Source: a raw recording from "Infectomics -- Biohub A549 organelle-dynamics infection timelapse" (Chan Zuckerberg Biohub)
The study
The archive films live A549 human lung adenocarcinoma cells carrying fluorescent reporters, on a combined label-free and light-sheet microscope, to follow organelles over time with or without flavivirus. With this marker there are 45 Zika virus fields (MOI 5, five wells) and 9 uninfected fields (one well).

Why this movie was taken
It is one field of that systematic collection, not chosen for what it shows; Zika virus, MOI 5. Left: fluorescence, green = SEC61B (endoplasmic reticulum), magenta = pAL17 (viral infection reporter). The record does not explain pAL17; from general knowledge, such sensors are anchored in the endoplasmic reticulum and move into the nucleus once cut by the viral protease. Right: label-free phase of the same field, one plane. 57 frames, 30 min apart, 5 to 33 h after infection (taking the archive's 'hours post perturbation' as the first frame); 0.260 µm per pixel. Nine frames are empty in the archive and shown black. Fluorescence is a projection that may not span the cells' depth, with gamma 0.7 and fixed contrast; the brightest parts can saturate. Bleaching, drift and focus are uncorrected.

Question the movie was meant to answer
Do the endoplasmic reticulum marker, the infection reporter and cell shape change over this period in virus-exposed cells, and if so when and in which cells?

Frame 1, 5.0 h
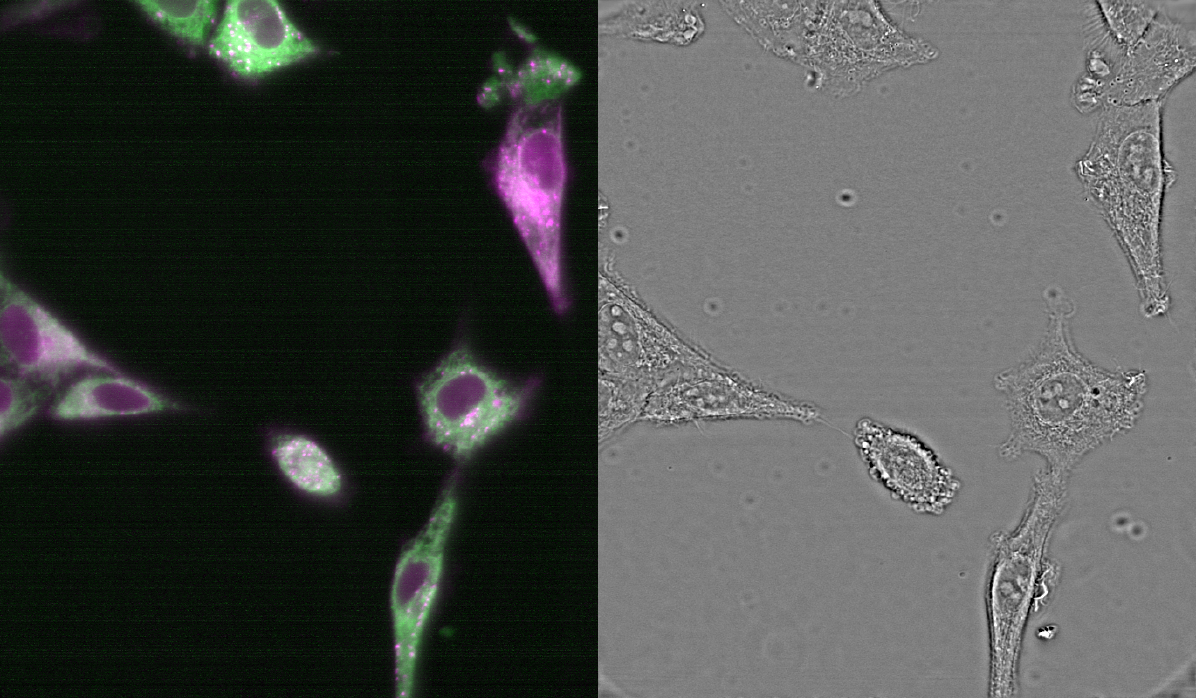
These A549 cells have just entered the part of infection in which Zika virus, if it has got in, translates its genome at the endoplasmic reticulum (ER). Viral protease, made as part of a polyprotein in the ER membrane, cuts that polyprotein, and in other work flaviviruses then remodel this membrane into replication compartments. SEC61B, part of the translocon, marks the ER; pAL17 probably reports protease activity by releasing a fragment that enters the nucleus.

At 5 h most cells still look healthy: they are spread or spindle-shaped, with clear nuclei and nucleoli in phase, and SEC61B fills the cytoplasm around nuclei that exclude it. pAL17 already gives a moderate nuclear signal in most cells, as well as cytoplasmic signal and puncta. Because nearly every cell shows it so early, it is probably largely baseline reporter, so a later rise in the nucleus relative to the cytoplasm will mean more than its presence now. The puncta may be lysosomes or aggregates. Expression also varies: one elongated cell is rich in pAL17 and poor in SEC61B.

One compact oval cell, with a rough, refractile edge and no clear SEC61B-free nucleus, has rounded up. It could be dividing, poorly attached or dying; one frame cannot say which, or tie it to virus.

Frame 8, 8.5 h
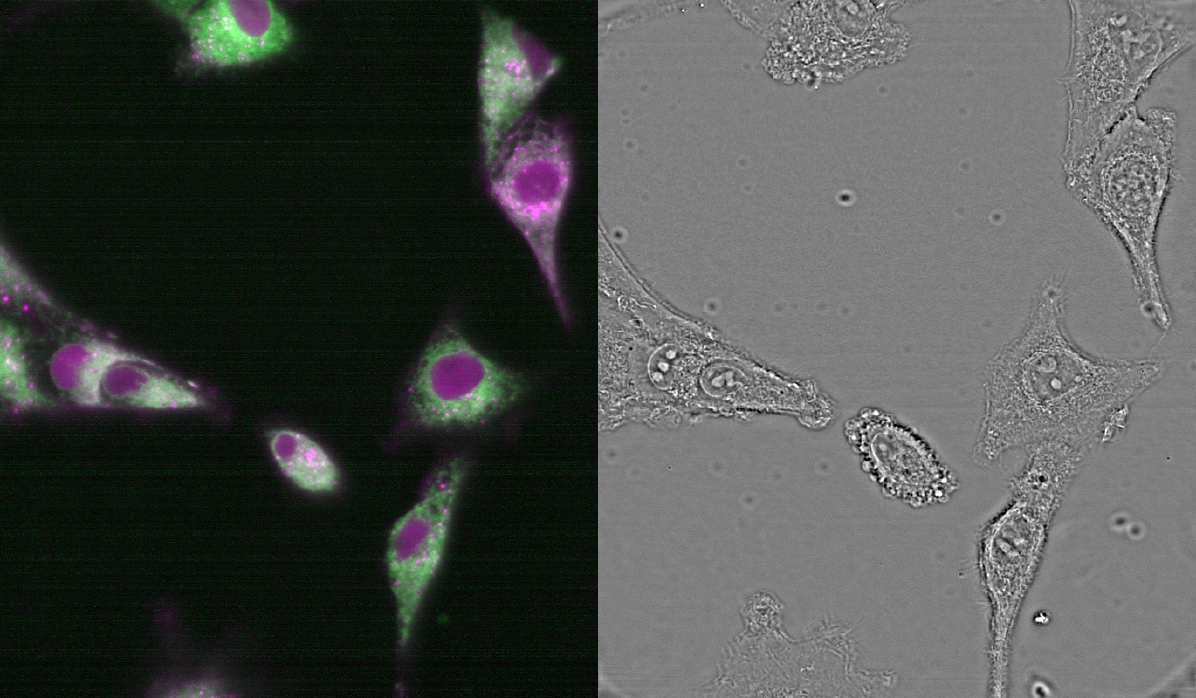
Over these 3.5 h, pAL17 shifts toward the nucleus in at least three cells, the direction expected if viral protease is beginning to release the reporter. Nuclear signal relative to the ER-rich cytoplasm roughly doubles in the star-shaped cell (about 0.5 to 1.1) and rises in the spindle cell below it (0.6 to 1.0); both nuclei brighten by about two-thirds. In the pAL17-rich elongated cell the ratio climbs less (0.5 to 0.8), mainly because its cytoplasm fades to a granular remnant with puncta beside the nucleus. Uninfected fields of this experiment show no such rise, and a comparable ER-anchored sensor began moving about 8 h after dengue infection [PMC9640912]. Cell thickness or reporter turnover could still contribute, so this is suggestive.

SEC61B still fills the cytoplasm without a clear collapse or new aggregate, and the spread cells keep crawling and extending processes, so no obvious viral damage is visible.

The compact cell has not divided and now shows a small SEC61B-free, pAL17-positive nucleus, making mitosis unlikely. It remains rough-edged and poorly spread, but is not clearly dying.

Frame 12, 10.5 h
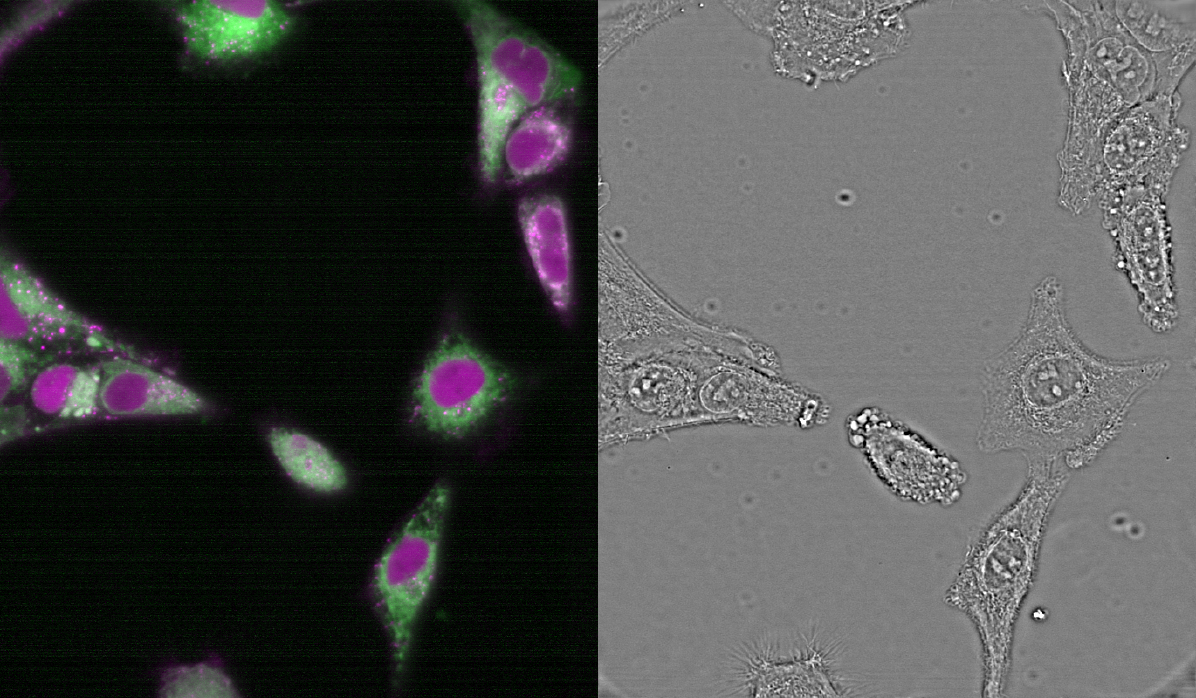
The pAL17-rich elongated cell divides, so it was still able to complete mitosis under Zika exposure. At 9.5 h two rounded daughters have replaced it, with pAL17 spread throughout and no distinct nuclei. By 10.0 h nuclei have re-formed and filled with pAL17, and the daughters are flattening. Such rapid refilling suggests nuclear import of a mobile reporter pool that already existed; a pAL17-rich cell dividing in an uninfected field refills its daughter nuclei too, so it does not require protease. This cell's earlier nuclear shift may partly reflect the approach to division, but the star-shaped and spindle cells move the same way without dividing: their nuclei now hold about 2.1 and 1.6 times the cytoplasmic signal.

In the left-hand cluster, the infection candidate's nuclear pAL17 brightens while SEC61B beside it gathers from a smooth field into bright, lumpy patches. Viral ER remodelling could do this, but so could ER stress, overexpression or cell overlap. The star-shaped cell keeps its reticular ER, so the reporter can shift before the ER visibly condenses.

The compact cell's nucleus becomes less distinct and its edge blebs remain, so its health is still uncertain. The cell at the lower edge retracts, leaving fine fibres, perhaps before mitosis.

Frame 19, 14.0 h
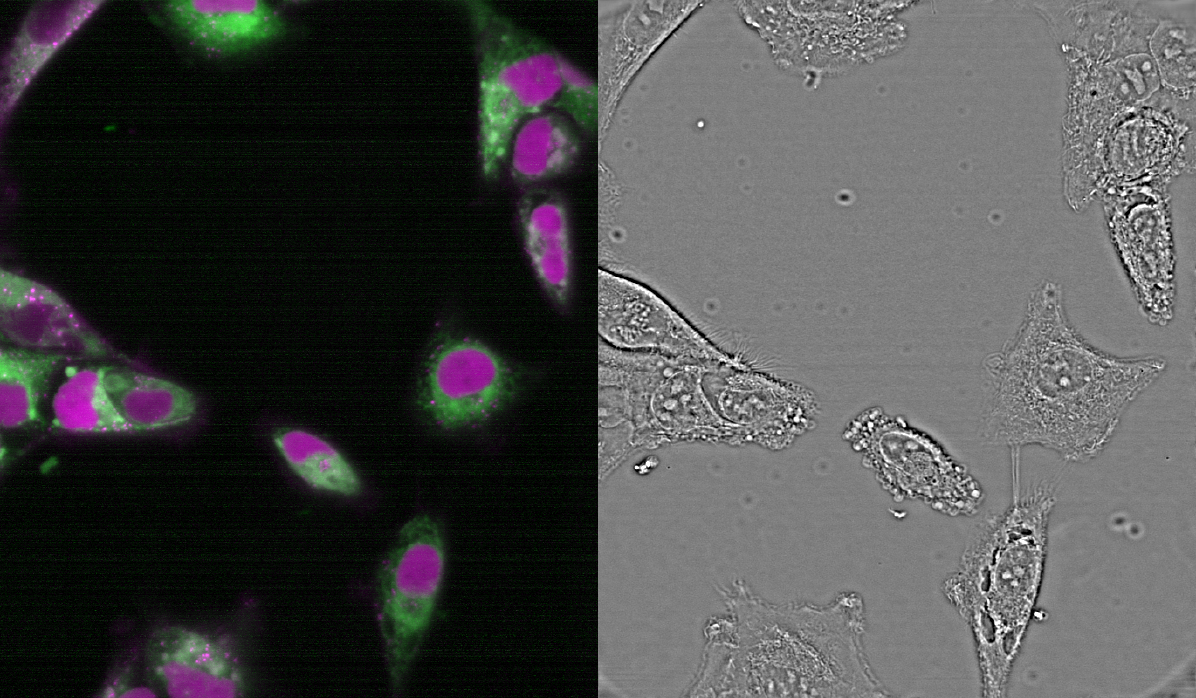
Over these hours pAL17 builds up in the nuclei of most cells without a preceding division, which fits protease release better than the rapid refilling after mitosis. The star-shaped and spindle cells show it most cleanly: both stay spread or spindle-shaped, and by 14 h their nuclei hold about 3.2 and 2.5 times the cytoplasmic signal. In uninfected fields of this experiment nuclei stay dimmer than the cytoplasm. The compact cell follows: its nucleus barely stood out at 10.5 to 11 h, appears as a paler crescent by 11.5 h, then fills steadily to 14 h, although it stays blebbed.

In the left cluster, the infection candidate's nucleus brightens further while its SEC61B forms dense globules and then a compact wedge against the nucleus; its tip neighbour keeps a dimmer nucleus and smoother ER. Both divided daughters also lose cytoplasmic pAL17 as their nuclei intensify.

The cluster's upper cell does the reverse: its nuclear signal drops between 13.5 and 14 h as it contracts, perhaps from mitotic entry or a focus change.

The lower-edge cell re-spreads, and a second pAL17-filled nucleus appears beside it by 14 h; a division just outside the field cannot be excluded. The spindle cell retracts on a thin tether and shows clefts along and beside its nucleus, which could be vacuoles or membrane folds.

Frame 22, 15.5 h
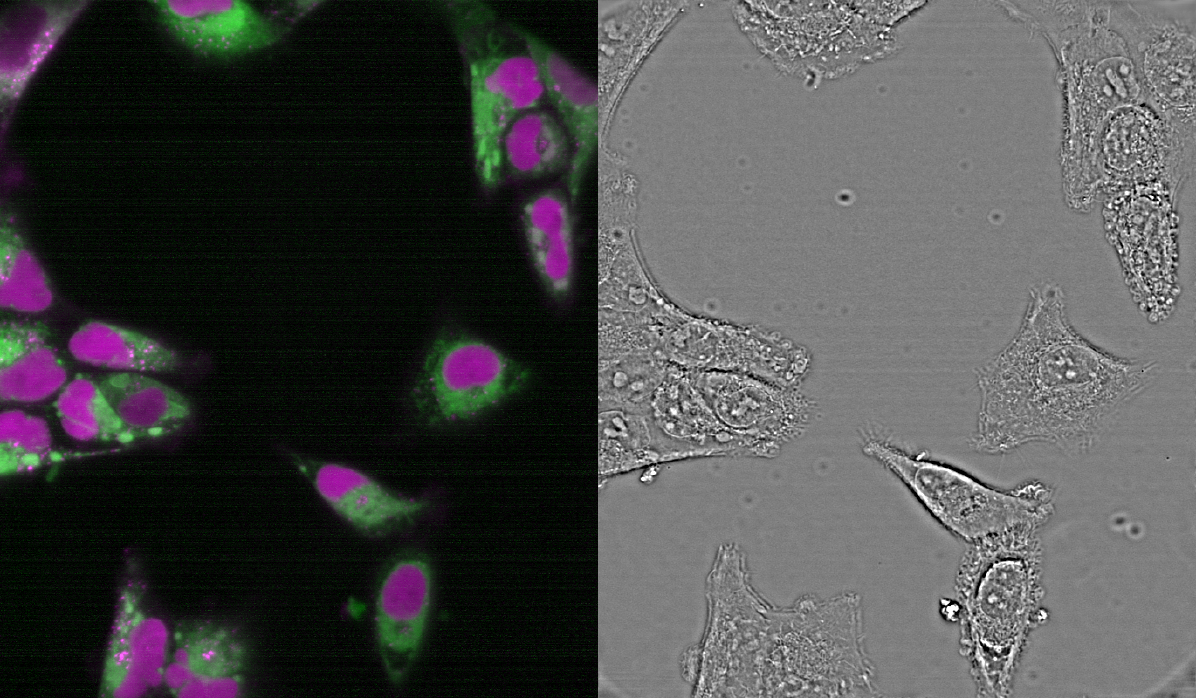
The left cluster's upper cell most likely divides, which explains its nuclear pAL17 drop at 14 h as mitotic mixing, not loss of reporter. By 14.5 h its place is taken by two bodies with diffuse or dim pAL17, one bulging and rounded in phase; by 15.0 h both have bright nuclei and are spreading. The image border cuts one of them, so it could be another cell moving in. Such quick refilling again needs no new protease cleavage.

The compact cell is recovering its adhesion: still blebbed at 14.5 h, it is smoother and rounded at 15.0 h, then spindle-shaped with a trailing process by 15.5 h. Its nucleus stays filled, so the pAL17 build-up was not simply a by-product of blebbing or dying.

The infection candidate keeps its dense SEC61B wedge, but its nucleus now looks indented, perhaps pressed by packed ER; the tip neighbour's nucleus stays dim. SEC61B globules in the upper-right cell become streaks, perhaps ER sheets or overexpression-induced stacks. The spindle cell's side clefts close by 14.5 h, but by 15.5 h clear spaces cap both ends of its nucleus, and SEC61B outlines the one toward its tail. That favours vacuoles that form and shift within the cell.

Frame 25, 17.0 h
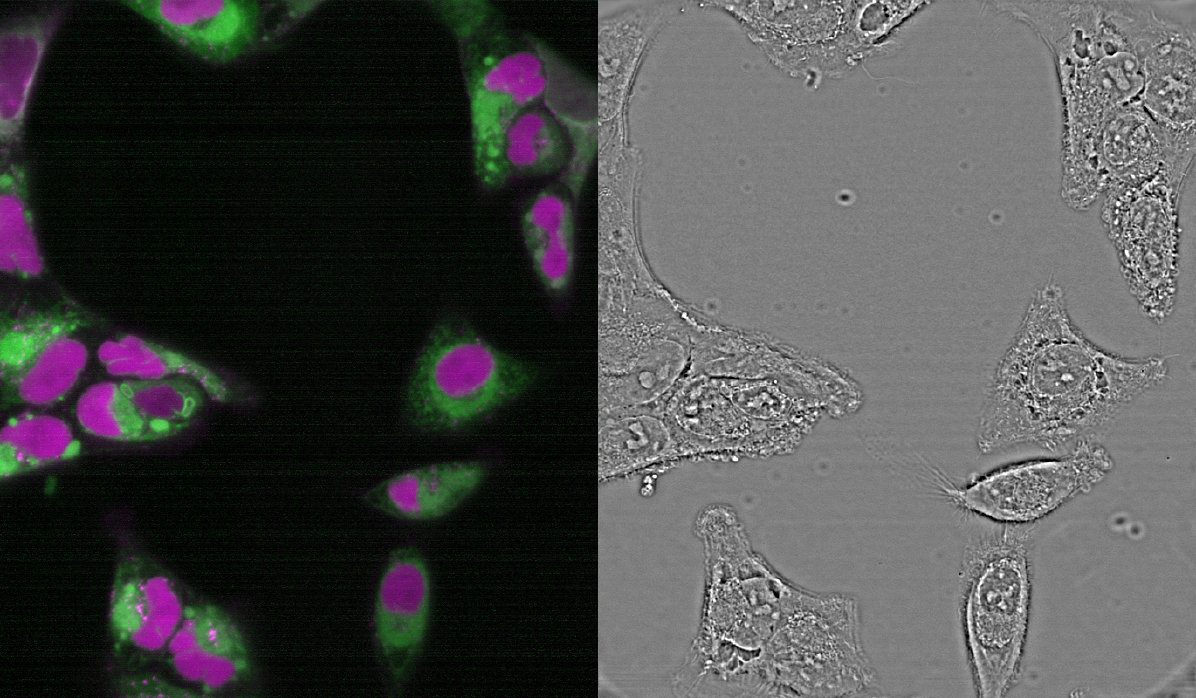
SEC61B membrane reorganises in the left cluster's tip cell. Faint loops at 16.0 h sharpen by 16.5 h into closed and folded rings beside the nucleus, which persist at 17.0 h. They could be swollen ER cisternae, ER wrapped around vacuoles, or membrane stacks caused by SEC61B overexpression. Its nuclear pAL17 is dim, but the surrounding cytoplasm has faded more, so the nucleus has gone from about 0.7 to 1.5 times the cytoplasmic signal since 11 h. A weak reporter that is partly cleaved would look like this, so the dim nucleus does not rule out protease activity.

The neighbouring infection candidate loses its nuclear crease and keeps a bright nucleus flattened against the SEC61B wedge, consistent with packed ER pressing on it. The upper cell's nucleus folds into lobes only at 17.0 h, probably under mechanical strain.

The compact cell pulls in its process, leaving retraction fibres, and reorients. Its nuclear signal shrinks and partly re-expands, probably through rotation or overlying ER. Phase-clear spaces spread: those at both ends of the spindle cell's nucleus widen at 16.0 to 16.5 h, and new ones appear in the upper-right, top, lower-edge and star-shaped cells. Zika causes ER-derived vacuoles in other work [PMC6971992]. The upper-right cell's SEC61B streaks return to globules, making stable stacks less likely.

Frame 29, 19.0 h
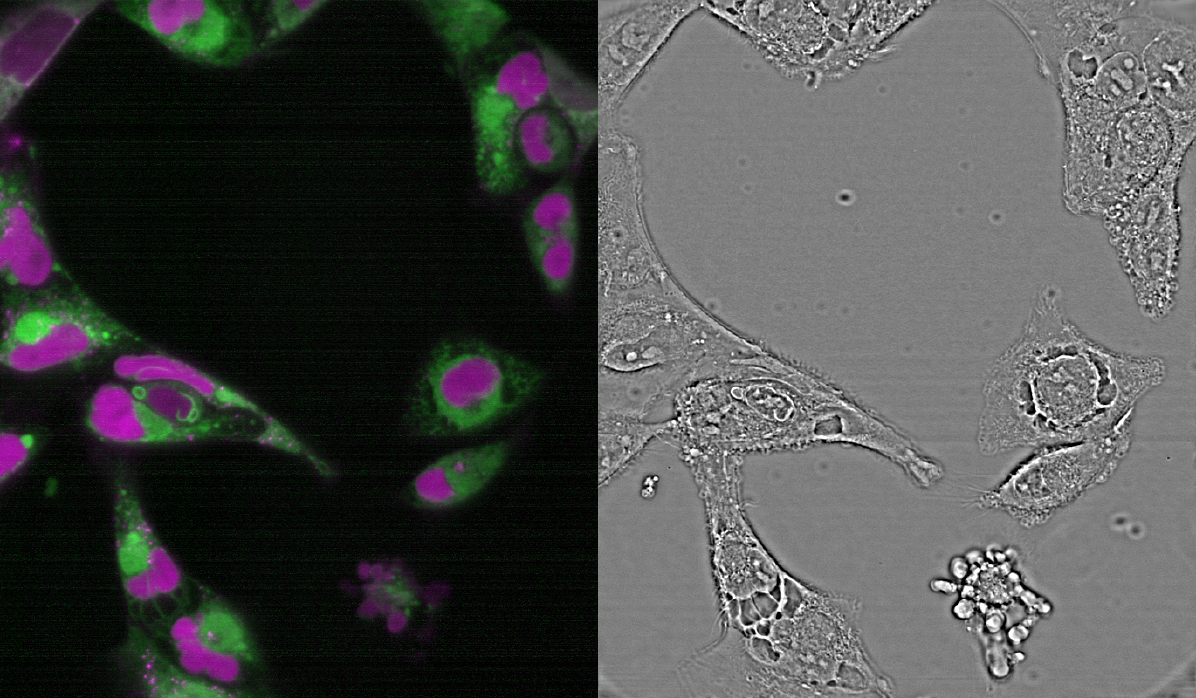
The spindle-shaped cell below the compact cell dies quickly. Still attached at 18.0 h, it is rounded with large blebs at 18.5 h, and by 19.0 h it has broken into a cluster of refractile blebs, with no intact nucleus and pAL17 spread among them. This looks like apoptosis, although no caspase or membrane-integrity marker confirms it. Its pAL17 had been clearly nuclear beforehand, about three times the cytoplasmic level, and it had carried perinuclear clear spaces, though its SEC61B stayed smooth. That history fits infection, but does not prove that the virus killed it.

Vacuolation also becomes sustained. Clefts enlarge around the star-shaped cell's nucleus and between the two lower-edge nuclei, where thin SEC61B strands border dark spaces; a similar space appears near the left cluster's tip. Their persistence favours vacuoles over folds: swollen ER, as reported in Zika infection, or other compartments pushing ER aside.

In the left cluster, the tip cell's rings persist. The upper cell's lobed nucleus lengthens as its process extends, supporting mechanical strain, while its left neighbour's nucleus curves around a compact SEC61B mass.

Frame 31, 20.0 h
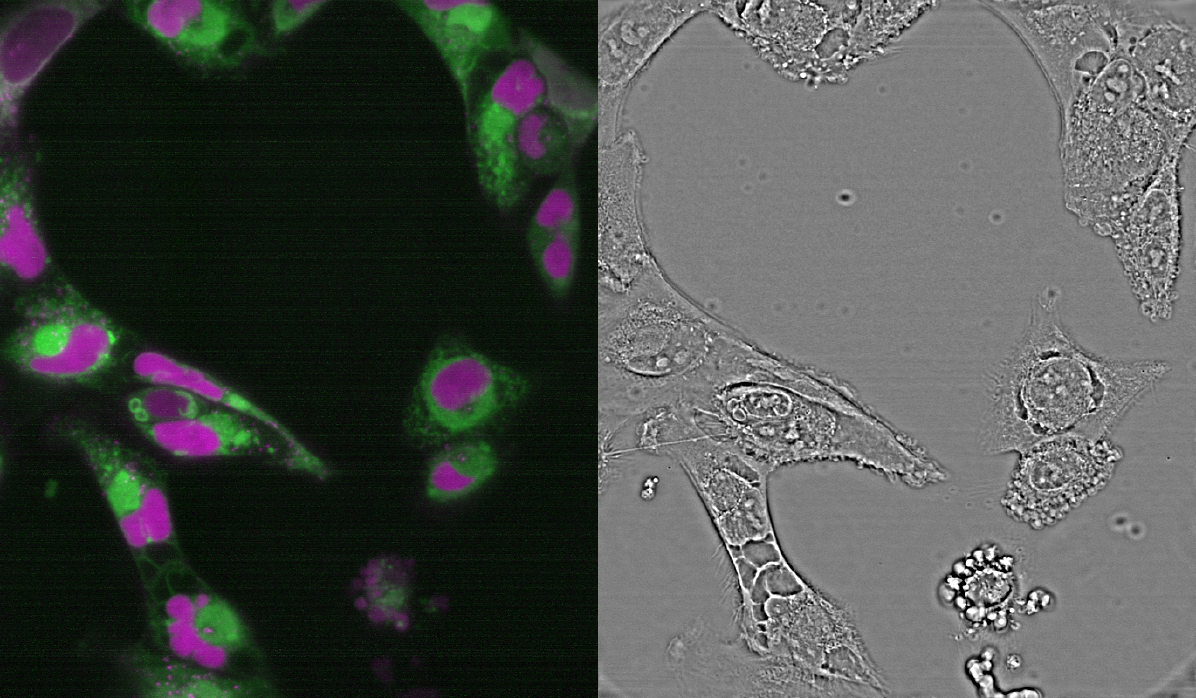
Vacuolation advances furthest between the two lower-edge nuclei, where separate spaces become a chain of large, polygonal compartments that nearly span the cytoplasm by 20.0 h. Thin SEC61B strands line them, so they may be swollen ER or other vacuoles with ER stretched over them. Around the star-shaped cell's nucleus the clefts instead narrow, so swelling is partly reversible. Both lower-edge nuclei remain pAL17-rich, but that link to Zika is only correlative.

The compact cell's recovery of adhesion was temporary: it shortens and blebs by 19.5 h, and by 20.0 h it is rounded with a blebbed rim. It keeps a distinct pAL17-filled nucleus, so contraction or early death are both possible. The dead spindle cell's remains scatter further.

The infection candidate retracts from its rear and slides under the tip cell's dim nucleus, carrying its SEC61B mass ahead. Two small SEC61B rings now sit beside that dim nucleus where one was seen; its oval outline raises the possibility of one cell enclosed by another.

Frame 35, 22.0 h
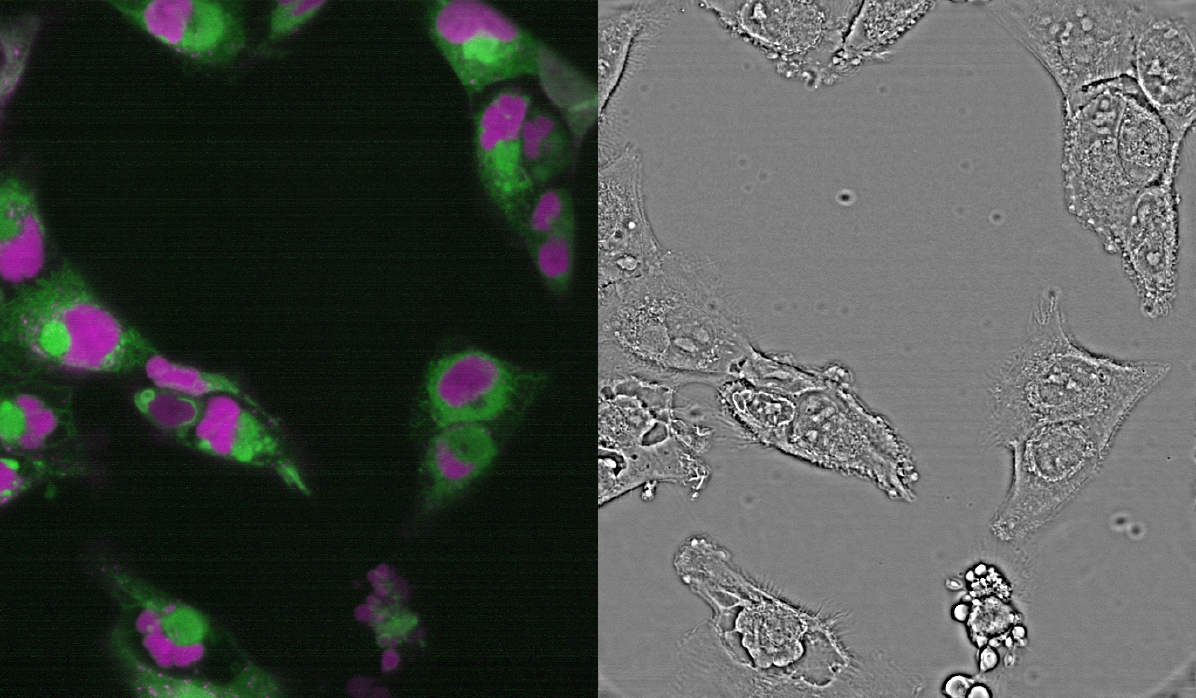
The two lower-edge nuclei separate into different cell bodies, each keeping bright nuclear pAL17 and a dense SEC61B mass. Their vacuolated bridge thins from 20.5 h to a strand at 21.5 h and is gone by 22.0 h, as the upper body migrates away and the lower one retracts. They may have been joined or overlapping cells, or one binucleate cell pulled apart. The chain of compartments is lost as the bridge thins, so some may have been gaps between stretched processes, though phase spaces remain inside both bodies.

The compact cell re-spreads with a smooth edge by 22.0 h, arguing against early death at 20.0 h. The star-shaped cell's perinuclear clefts close by 21.0 h.

The infection candidate's nucleus moves past the ringed cell and turns crosswise behind its SEC61B mass. The ringed cell keeps its dim nucleus and separate oval outline, supporting but not proving enclosure. The left neighbour's SEC61B condenses into a ball; such compact masses could reflect viral remodelling or overexpression.

